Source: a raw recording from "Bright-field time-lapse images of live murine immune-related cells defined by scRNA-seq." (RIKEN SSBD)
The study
The depositors filmed single live mouse cells without labels, then isolated each with an automated cell picker and assigned its type by single-cell RNA sequencing. One set covers three cell lines (T cell, leukemia, hematopoietic progenitor); the other covers primary blood CD4+ T, CD8+ T and B cells.

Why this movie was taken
It is one of many recordings in a collection pairing bright-field movies with sequencing-defined types; it was not chosen for any event. This cell was assigned to the leukemia line; that the lines were imaged as a mixture is inferred from the file name. Single panel, greyscale transmitted light, one focal plane, Nikon Ti2-E inverted microscope, 20x objective. Brightness is optical contrast and depends on focus; there is no reporter. 30 frames, 1 min apart, 0 to 29 min. The field is a 32 x 32 µm crop, enlarged 4x to 0.08 µm per pixel, with one fixed contrast and no frames dropped or averaged. The crop appears re-centred on the cell (inferred), so travel across the dish cannot be read. No treatment or stimulus is recorded; medium, temperature and substrate are unknown.

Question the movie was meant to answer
What do the outline, surface and internal texture of this cell look like from minute to minute, and do they change over 29 min?

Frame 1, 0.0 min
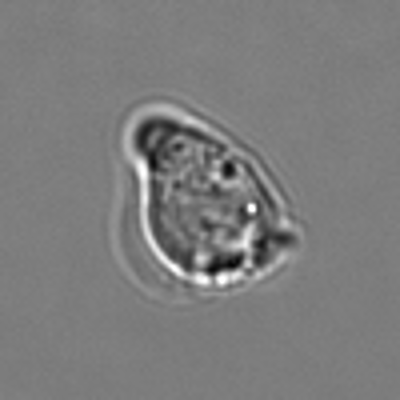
This is a single living mouse leukemia cell, a blood-derived cell with a large nucleus and a thin rim of cytoplasm holding mitochondria, vesicles and lipid droplets. Beneath its membrane, an actomyosin cortex sets the shape: tension rounds the cell, while local actin assembly, or pressure pushing membrane off a weakened cortex, makes protrusions. Leukocyte-lineage cells can remodel this cortex within seconds to minutes, so one-minute sampling should catch lasting shape changes but miss brief blebs. With no stimulus recorded, the movie probes spontaneous behaviour.

The cell is already out of round, roughly 11 by 15 µm, so its cortex is not under uniform tension. It extends a blunt, rounded lobe at one end and a small stub near the opposite end. A faint curved line stands up to about 3 µm off one flank, probably the edge of a thin lamella or a clear bleb, though a diffraction fringe is possible. The cytoplasm is granular, with a dark round body of about 1 µm, perhaps a vacuole, and a compact refractile granule or lipid droplet. Dense material crowds the margin beside the stub. The smoother interior may be nucleus, but no nuclear border is clear. The continuous outline suggests an intact cell; a single frame cannot show which end leads.

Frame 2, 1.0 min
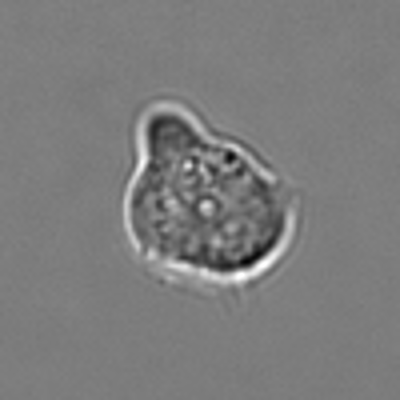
The cell redistributes its volume within a minute: the main body rounds and broadens to about 13 µm, while the blunt lobe persists as a knob about 4 µm wide with a distinct neck. Cortical tension has probably pulled the body toward a sphere, with a local band of contraction or a weaker cortex keeping the lobe separate. The opposite stub is gone, replaced by a smooth bulge, so it was a short-lived protrusion that was probably retracted or absorbed.

The flank beside the earlier faint line has swelled outward, and that line is no longer there. Granular cytoplasm may have filled a clear bleb, or a thin lamella may have withdrawn; this makes a mere fringe less likely. Faint streaks outside the far margin could be retraction fibres.

Inside, granules are rearranged and a round, ringed body of about 1 µm lies near the centre, either a vesicle or droplet moved there or one brought into focus. Two gaps in the bright rim probably mark thin or out-of-focus edge, since the contents remain contained.

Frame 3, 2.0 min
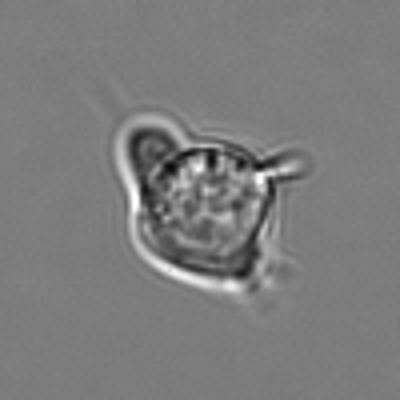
The cell contracts its main body and reshapes the flank opposite the lobe. The body narrows from about 13 to 11 µm. Its volume is unlikely to have fallen that much in a minute, so it has probably become taller, and a focus shift may add to the change. The smooth bulge is replaced by a nearly straight edge between an angular corner and a new finger about 4 µm long and under 2 µm wide. Either actin or pressure pushed the finger out at 4 µm/min or more, or the contracting flank left it behind where membrane was anchored. The straight edge and the faint, frayed material outside the corner favour some anchoring and retraction.

The lobe persists and now holds a ringed internal body, so cytoplasm fills it. A dark arc sets it apart from the body, perhaps a contracted neck or overlap. Faint paired lines beyond its tip could be out-of-focus fibres. Coarser internal granularity fits crowded organelles, but also altered focus.

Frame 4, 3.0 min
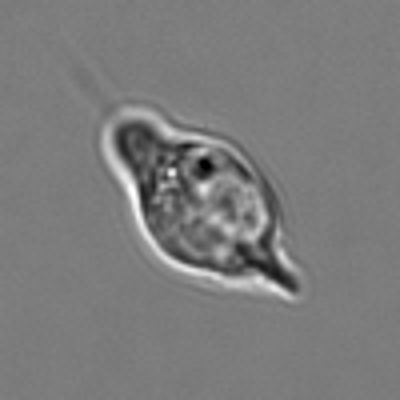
The cell now stretches along a single axis into a spindle about 20 µm long and 10 µm wide, with the lobe at one end and a tapered process of about 4 µm at the other. The side finger is gone. The cell either withdrew it and drew out the angular corner, or the finger's base slid along the cortex to become this process; one-minute sampling cannot separate these. The dark arc across the lobe's base has gone and the neck is smoother, so cortical constriction there has probably eased.

Small granules gather on the lobe side, while a smoother, rounded region, possibly nucleus, lies toward the tapered process. A dark body of about 1.5 µm, perhaps a vacuole or droplet, stands out, though focus may have revealed it. The paired lines beyond the lobe persist and now reach about 7 µm, favouring a real thin tether or fibre. If it is a trailing fibre, the lobe would be the rear, as in leukocyte uropods, but travel cannot be read here.

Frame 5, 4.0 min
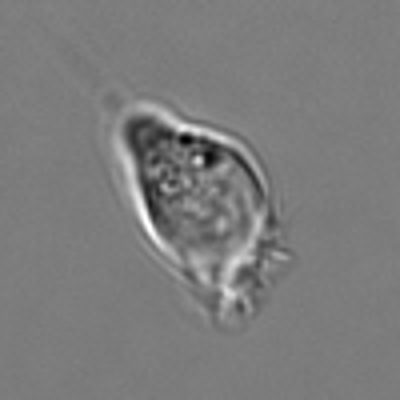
The cell replaces its single tapered process with a broad, thin, ragged margin about 10 µm across, so protrusion at this end is now spread out rather than confined to one finger. Short spikes and folds, one nearly 2 µm long, rise from this margin, while the rest of the outline stays smooth. Branched actin networks probably drive it as a ruffling lamella with filopodia-like spikes. A collapsing process that leaves wrinkled membrane would look similar, but the breadth favours new protrusion. The frayed material at 2.0 min may therefore have been ruffling too, not just retraction.

At the opposite end the lobe narrows into a smooth cone, its neck nearly gone. The tether, though fainter, remains in line with it, can be followed for about 9 µm, and has a small swelling where it meets the lobe. Granules still cluster on this side, with the smoother, probably nuclear region ahead of them. This resembles the front-rear layout of migrating leukocytes and strengthens the uropod reading, though travel remains unmeasured. Two dark bodies now sit near one flank where one was clear before; movement or focus could explain this.

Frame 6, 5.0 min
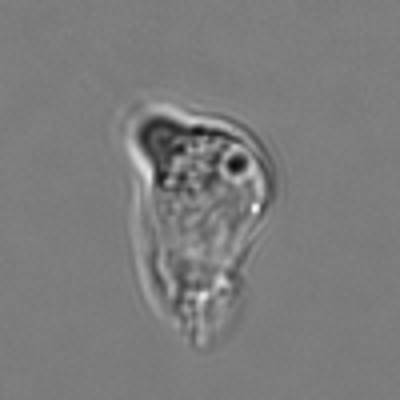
The cell reorients its active front while pinching its rear lobe off again from the main body. The ragged margin of spikes along one flank has withdrawn, and the protruding end now tapers to about 5 µm, with lengthwise ridges and folds. A smooth, clear strip, about 2 µm wide and 11 µm long, appears along the opposite flank, probably a thin lamella. Protrusion has therefore probably shifted from one side to the other, turning the cell's axis by roughly 20-25°, although rotation of the whole cell could contribute.

The cone becomes a knob again, with concave shoulders, fitting renewed actomyosin contraction at its neck. The lobe looks smooth and dark, and granules crowd just ahead of it, so they may be held out of it. The tether fades to a barely detectable streak but stays in line with the lobe, where a small swelling still marks its base; defocus or thinning explains this better than detachment. A dark body with a pale ring, probably a vacuole or droplet, lies near the flank; a bright granule lies about 4 µm from it. If this is the granule that adjoined it before, the two have separated.

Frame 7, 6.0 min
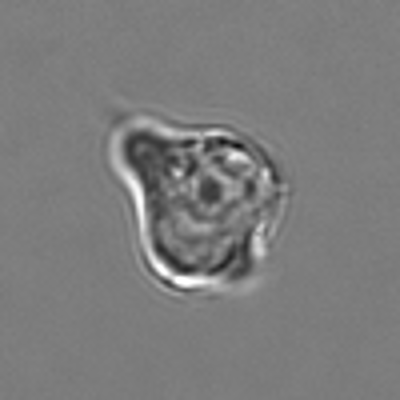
The cell collapses its ridged protrusion and pulls that end into a smooth, rounded margin, shortening from about 19 to 14 µm along the old lobe-to-front axis. Spikes, folds and the clear strip along the flank are gone; a steep optical edge replaces them, fitting a thicker margin under cortical tension. Probably the actin supporting the front was disassembled while actomyosin contraction drew cytoplasm back, as in a pause or turn between protrusions.

The lobe outlasts this collapse, though its base broadens, so it is more stable than the front. The faint tether still extends from its tip and is slightly clearer close to the lobe, so the fibre has probably stayed attached throughout. On the opposite flank, a thin curved outline stands about 2 µm off the granular body, near a dark corner. It could be a new lamella, a bleb or leftover membrane.

Organelles now look coarser, and a dark body of nearly 2 µm lies centrally. The flank vacuole may have been carried inward, but focus changes prevent a secure match.

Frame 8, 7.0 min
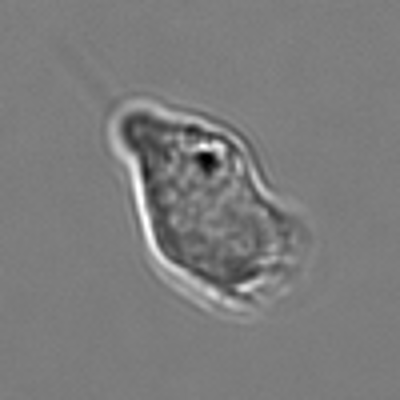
The cell rebuilds a broad front opposite its lobe, ending the previous minute's collapse and restoring an elongated shape about 20 µm long and 10 µm wide. A thin, ridged fan now extends about 3 µm beyond the granular body from the side where the curved outline and dark corner stood. That outline was therefore probably an early lamella rather than leftover membrane, and the collapse was more likely a turn than a full pause. Branched actin assembly probably spreads the fan while contraction narrows the body behind it; a clear bleb is less likely given its folds.

The lobe persists as a blunt cone. Its paired-line tether is clearly visible again for about 6 µm along the same line, as expected of one lasting fibre passing in and out of focus. A very dark body with a bright edge, probably a vacuole or droplet, lies toward the lobe, with finer-textured, possibly nuclear material ahead. The polarity layout seen at 4.0 min has thus returned, although focus may exaggerate the internal change.

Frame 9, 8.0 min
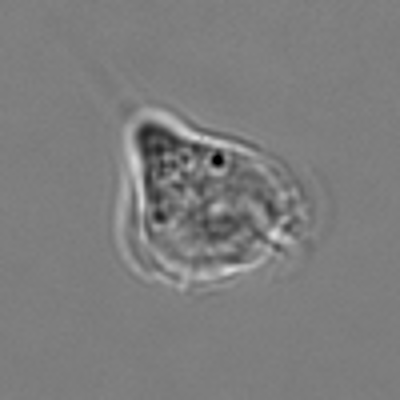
The cell shortens and broadens from the elongated form into a wedge about 16 µm long and 13 µm wide, as its ridged fan gives way to thin margins at two places. At the front, the folds condense into a small, rough patch with a faint arc about 2 µm beyond it. Along one flank, a second clear rim stands about 2 µm off the granular body and ends near a short spike. Branched actin has probably begun assembling there while the first fan folds back, so the two regions may be competing. A passive lift or fold of membrane could also leave such a rim.

The lobe loses its neck and becomes the wedge's apex, still in line with the faint tether, so its rear identity probably persists. Small vesicle-like granules now reach well into it, which weakens the earlier idea that they are held out. The large dark body is probably the same vacuole or droplet, now compact and ringed because it is in sharper focus; a second lies near the flank.

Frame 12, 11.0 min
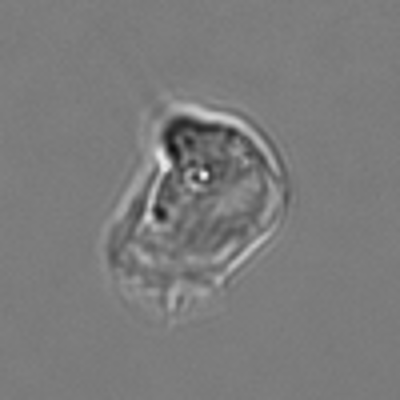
The cell steers, swinging its front about 60° around a persistent rear lobe and settling the contest between two protrusion sites in favour of the flank. At 9 min the old front is a pointed, straight-edged flap, with folds and short spikes along the neighbouring margin; by 10 min the flap has been drawn into a smooth oval about 17 µm long, with coarse folds at its leading end. By 11 min a thin, ridged fan reaches about 3 µm beyond the granular body, continuous with a clear lamella along the flank. Branched actin assembly probably shifted there while the losing flap collapsed.

The faint tether keeps nearly the same direction while the front swings, favouring front relocation over whole-cell rotation, and weakening that alternative at 5.0 min. A sharp notch now cuts in beside the lobe, probably from local contraction or bending. Granules stay toward the lobe, with smoother, probably nuclear material ahead. Bright and dark spots exchange prominence between minutes, so focus prevents secure tracking of single vesicles or droplets.

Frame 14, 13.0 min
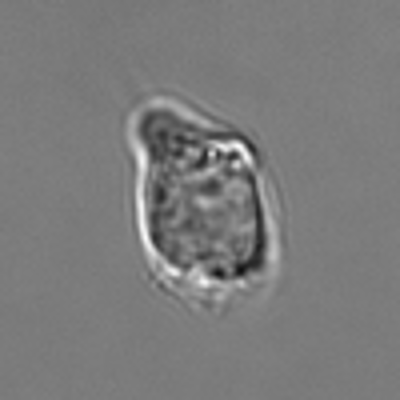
The cell retracts its flank lamella, brings the front back toward its long axis and then draws it in, so the flank's win at 11 min was temporary. By 12 min the flank lamella is a strip only about 1 µm wide, while the leading margin is broad and ragged with a very thin sheet spreading about 2-3 µm ahead of it, probably on new branched actin. By 13 min both the strip and the sheet are gone, and folds reach just 2-3 µm beyond a smooth body about 10 µm wide. Actin assembly has probably weakened there while cortical contraction recovers the membrane. A thin margin along the opposite flank could be a new protrusion, but a focus fringe is possible.

The rear lobe stands out as a knob at 12 min, beside a smooth shoulder bulge that becomes a creased corner a minute later. Contraction probably pulled the shoulder in; a bleb that refilled is less likely. Granules now crowd beneath that crease at the lobe's base, where a bright refractile granule persists through 12 min. The body ahead turns mottled, obscuring any nucleus. The rear thus remains steadier than the front.

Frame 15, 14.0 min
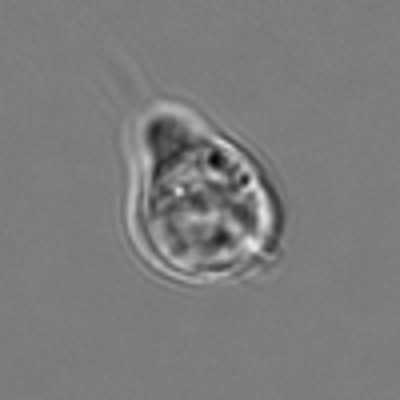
The cell folds in its narrow front and rounds its main body, shortening from about 17 to 15 µm at nearly constant width, so that its outline area falls by close to a tenth. The ragged leading folds are replaced by a smooth, curved margin, leaving only a short spur of 1-2 µm at one front corner. Cortical contraction has probably overtaken actin assembly, much as at 6.0 min, and the spur may be the folded remnant of that front. A smooth double contour, up to 2 µm wide, now follows the front and one flank. It could be a new thin lamella, but a focus fringe around a taller, rounder body would look similar.

The creased shoulder has filled out into a convex flank, so the pinch there was brief. The lobe persists as a smooth knob with its paired-line tether visible for about 6 µm in the same direction, so rear identity survives another front collapse. Granules sit just ahead of the lobe, beside two dark round bodies of about 1 µm, probably vacuoles or droplets; focus may explain their clarity and the lobe's smoothness.

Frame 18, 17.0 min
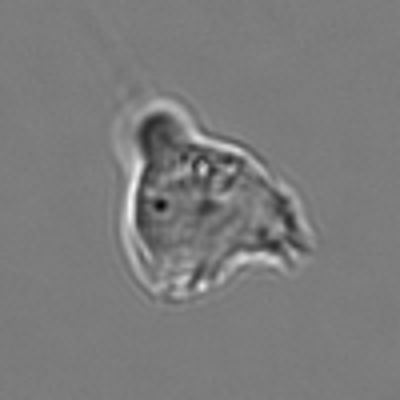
The cell rebuilds, collapses and then splits its front, ending with two protrusions competing ahead of one rear lobe. By 15 min it stretches to about 18 µm, with a ragged tip growing from the corner that held the spur, so the spur was more likely a foothold for renewed actin assembly than only a remnant. By 16 min the body is compact again, about 10 µm wide, with two small rough patches at its leading margin. By 17 min folded, spiky arms about 12 µm apart extend near those sites, probably from separate branched-actin networks, while the smooth concave edge between them may be under cortical tension.

The body's coarse mottling smooths as the arms spread, fitting a flatter, thinner cell, though focus contributes. The flank's double contour narrows too, favouring the thick-edge fringe over a lamella at 14 min. Granules crowd at the base of the steady lobe. The tether reaches the crop edge at 15-16 min, about 9 µm away, but it could already be followed for 8-9 µm at 4 and 10 min, so its new clarity need not mean that it has lengthened.

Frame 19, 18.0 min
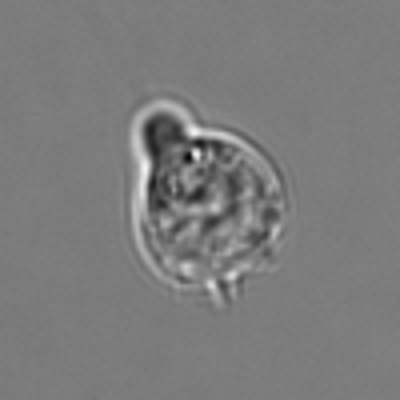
The cell withdraws both competing arms and rounds its body to about 11-12 µm across, so neither front wins the split seen at 17 min. The farther arm shortens by roughly 3 µm into a convex flank, and the concave edge between the arms fills out. Cortical contraction has probably again overtaken actin assembly, as at 6 and 14 min. Two short spikes, up to about 2 µm long, remain near the inner side of the other arm. They may be folds or retraction fibres left behind, or a foothold for the next front, as the spur proved at 15 min.

Coarse mottling returns as the body rounds, strengthening the link between internal texture and cell thickness, though focus still contributes. The rear lobe persists as a knob about 4 µm wide, with a refractile granule still at its base, probably the same one. The tether fades almost to nothing, leaving a very faint streak along its former line, so it is probably defocused rather than detached.

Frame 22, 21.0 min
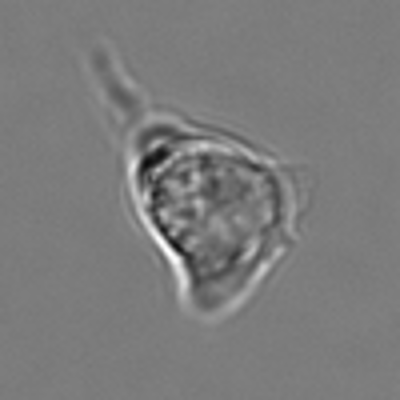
The cell resolves the contest between its two fronts, and the site that kept the short spikes becomes the leading end. By 19 min both arms are back: a blunt lateral one about 4 µm wide and a ragged one where the spikes were. The withdrawal at 18 min was therefore a pause, and the spikes probably marked a foothold. By 20 min the lateral arm has given way to a smooth, clear crescent, while the other front broadens into folds. By 21 min that front is a smooth, organelle-poor cap reaching about 3 µm beyond the granular body. The change from ruffles to smooth cap suggests pressure inflating a bleb; a flattened lamella is also possible, and fits the thin, spiked flank margin better.

The tether sharpens steadily from 19 to 20 min and at 21 min turns much thicker, beaded and slightly bent over about 6 µm, just as the rear lobe flattens. Lobe cytoplasm may have been drawn into the tether, though focus could exaggerate its thickness. The granular body is now sharply bounded, with a dark body at the lobe's base.

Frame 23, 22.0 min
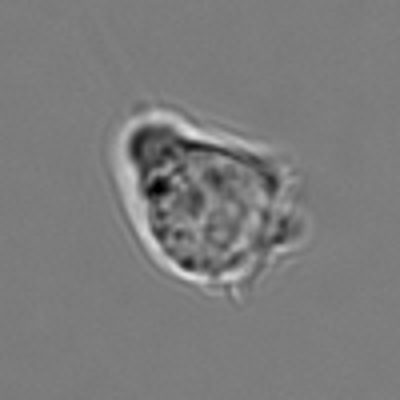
The cell withdraws the smooth cap that won the front at 21 min and shifts protrusion to the flank margin that already carried spikes. It shortens from about 17 to 14-15 µm as the cap's end becomes a rounded margin with a spike about 1 µm long, probably a retraction fibre or folded membrane. A ruffled patch now projects 2-3 µm from the flank, fitting new branched-actin assembly there. Such rapid loss suits a bleb recovered by cortical contraction, but a lamella could also fold back within a minute.

The rear lobe refills into a dark knob about 4 µm wide while the thick, beaded tether thins to a tiny nub and a very faint streak. Cytoplasm may have flowed back from the tether, but a broader bright rim points to rounding or defocus. The streak still runs along the former line, so the fibre is probably attached. The dark body, probably the same vacuole or droplet, now lies about 2 µm farther from the lobe's tip. Internal mottling coarsens only slightly.

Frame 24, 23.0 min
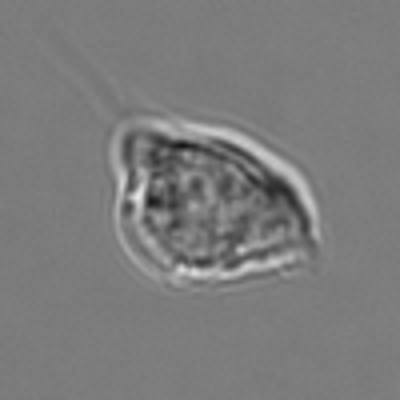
The cell advances into the flank ruffle that appeared at 22 min and fills it with cytoplasm, turning a rounded body into a wedge about 18 µm long that tapers to a new front. Its outline area is the largest of the recording so far, fitting a well-spread cell. The spike at the abandoned front is gone, and that margin is now nearly straight and ridged. Branched-actin assembly probably extended the ruffle while contraction along this margin moved cytoplasm forward. The paired folds along the opposite flank may be membrane drawn taut toward the tip.

The rear lobe flattens into a blunt corner as its tether sharpens over about 8 µm, having swung by less than 10°, so defocus probably hid most of it at 22 min. Beside the lobe, a smooth, clear rim about 2 µm wide separates from the granular body, crossed by a bright strand. It could be a bleb lifted off the cortex or a thin lamella; a focus fringe explains the strand less well. The dark body stays near the lobe's base.

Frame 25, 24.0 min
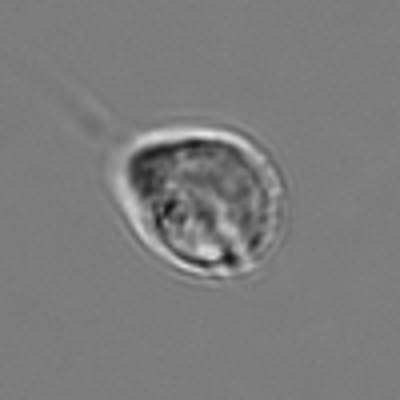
The cell abandons the front it was filling and pulls that cytoplasm back into a compact teardrop, shortening from about 18-19 to 14-15 µm, with the lobe end as its apex. The wedge therefore lasted no more than a couple of minutes, and outline area falls by about a quarter, the sharpest compaction so far. Cortical contraction has probably overtaken actin assembly again. A beaded, clear crescent about 1-1.5 µm wide lines the former leading side, perhaps wrinkled membrane from the collapsed front or a new thin lamella. A bright streak between dark spots runs inward from the margin, fitting a fold or cleft where the front was drawn in.

The clear rim beside the lobe is gone, replaced by a smooth edge. This speed favours a recovered bleb, though a lamella could also withdraw. The lobe is now a smooth, dark corner. The tether swings about 10° further, to nearly 20° from its direction at 15-16 min, so the cell or its rear contact has turned a little; it reaches faintly for about 9-10 µm with a swelling 2-3 µm from the cell. Lobe material may have entered it, but its blurred outline leaves focus as an explanation.

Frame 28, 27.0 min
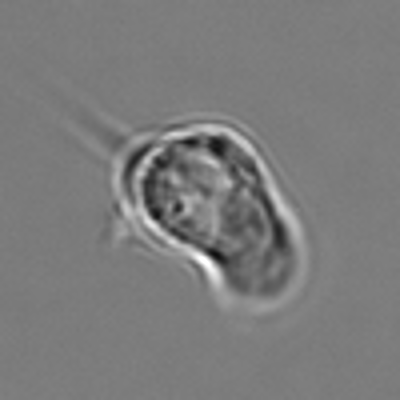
The cell opens two new fronts, then extends a thicker lobe between them. By 25 min the clear crescent becomes a cap with tiny spikes, favouring new protrusion over wrinkled membrane at 24 min. By 26 min that side is a smooth bulge, while a ragged, ridged fan about 10 µm long spreads along the opposite flank, probably driven by branched actin.

By 27 min both have given way to a smooth, finely granular lobe about 6 µm wide, extending about 5 µm from the margin between them. Contraction probably pushed cytoplasm into it, as the sharp concave flank at its base suggests. It could be a pressure-driven bleb or an actin-filled pseudopod. A small tuft near the rear is probably the fan's remnant.

The tether keeps its direction and joins an outer membrane standing about 1-1.5 µm off the granular body. The organelles may have advanced while anchored rear membrane lagged, though a bleb is possible. Dark bodies stand out at 26 min and then fade, so focus prevents secure tracking.

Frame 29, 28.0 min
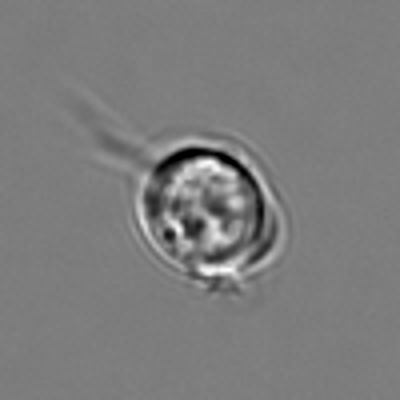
The cell empties the lobe it had just pushed out and rounds almost completely, shortening from about 18 µm to a nearly circular granular body about 10 µm across. Cortical contraction has probably pulled the cytoplasm back from the lobe. So large a fall in outline area suggests the cell also became taller, which fits its steep, dark margin and coarse mottling, though focus contributes. This is its most complete rounding so far, but earlier collapses were brief.

On the former lobe side, a clear crescent about 1-1.5 µm wide remains outside the granular body, probably lobe membrane lagging behind the organelles; a new bleb or thin lamella would look similar. Beside it, a tuft of spikes about 1 µm long could be folded membrane, retraction fibres or a foothold for renewed protrusion.

At the rear, the gap beneath the outer membrane has closed, favouring a temporary separation. The tether keeps its direction over about 8-10 µm and looks thick near its base, so rear identity probably survives even without a distinct rear lobe.

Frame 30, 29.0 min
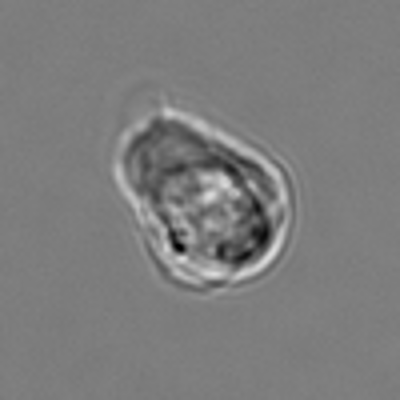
The cell ends its near-complete rounding within a minute, pushing a broad, smooth lobe out on the tether side and lengthening to about 16 µm. This lobe is about 6-7 µm wide and reaches 4-5 µm beyond the granular body. Its few visible organelles suggest that pressure drove cytosol or a bleb forward while organelles stayed behind; refilling of the old rear lobe or an actin-driven pseudopod could look similar. A very faint arc stands about 2 µm outside the lobe, perhaps a thin sheet ahead of it, which would fit an active front, although a focus fringe is possible. The tether is no longer visible, so it may be absorbed, detached or defocused. If the lobe is a new front, polarity has reversed, so the rear identity inferred at 28.0 min is less secure.

The opposite margin has lost its spikes, so the tuft did not become a foothold. A clear strip up to about 2 µm wide now lines one flank, probably thin lamella or loosely spread membrane. The dark body near the other flank barely moves, while finer mottling fits renewed spreading or changed focus. The recording ends with the cell intact and still remodelling.

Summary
This leukemia cell repeatedly remakes its front while mostly keeping one rear. Branched actin assembly probably pushes out folded or ruffled lamellae, pressure may inflate the smoother lobes, and cortical actomyosin contraction probably pulls both back; none of these molecules was imaged. The cell stretches into a spindle by 3 min, grows a ragged front at 4 min, collapses it at 6 min and rebuilds a fan at 7 min. Its front swings to one flank by 11 min, returns toward the axis at 12 min and is folded in by 14 min. Two arms compete at 17 min, withdraw at 18 min and return at 19 min; one becomes a smooth cap at 21 min, withdrawn by 22 min. A new wedge lasts only about two minutes, and a thick lobe at 27 min is emptied by 28 min, when the granular body is nearly circular. A uropod-like rear lobe persists to about 22 min, then flattens into a corner. A tether of varying clarity, visible at most times from 2 to 28 min, stays on that side and swings by only about 20°. At 29 min a broad, organelle-poor lobe fills the tether side, leaving the final polarity uncertain.

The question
The movie answers clearly for the outline and surface, and partly for the internal texture. The outline changes almost every minute, among spindle (3 min), fan-fronted (7 min), wedge (23 min) and nearly round (28 min) forms; its area ranges from about 140 to 200 square µm. The surface is smooth over the rear lobe and rounded margins but spiked or folded at many fronts (4, 5, 13, 17 and 22 min); smooth protrusions appear at 21, 27 and 29 min. The interior shifts between fine granules and coarse mottling, with dark round bodies and refractile granules. Single-plane focus prevents secure tracking of organelles or the nucleus. One cell cannot show what is typical: of three other recordings of this line, two also keep a knob-like rear for long periods while fronts change, and one shows no lasting knob. One-minute sampling misses brief blebs.

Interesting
1. The rear outlasts successive fronts: the lobe until about 22 min, and the tether until 28 min. A stable uropod with an adhesive fibre could hold polarity while fronts compete. I am fairly sure of the persistence, but unsure of its function. In T cells, a stable uropod needs microtubules, and losing it makes cells turn often [PMC2808253]. Uncropped tracking, ezrin or myosin reporters, microtubule disruption, and laser cutting of the tether would test it.

2. Fronts form and collapse within minutes, with marked compaction at 14, 16, 18, 24 and 28 min and a milder one at 6 min. This could reflect feedback between protrusion and contraction. The collapses are clear, but outline area shows no regular rhythm. T cells migrating in 3D matrix cycle their shape about every 100 s [PMC9090490], too fast for one-minute frames to resolve. Faster imaging of F-actin and myosin in many cells, with ROCK or Arp2/3 inhibition, would test it.

3. Coarse mottling tends to accompany a small, rounded outline (14, 16, 18 and 28 min) and to fade as the cell spreads (7, 17 and 29 min). The inverse link is moderate, and the compact cell at 24 min is only average. Similar links appear in two other recordings of this line. Texture may report cell thickness rather than organelle state, which matters for label-free classification. I am moderately sure; focus is the main alternative. Z-stacks or quantitative phase imaging would separate them.

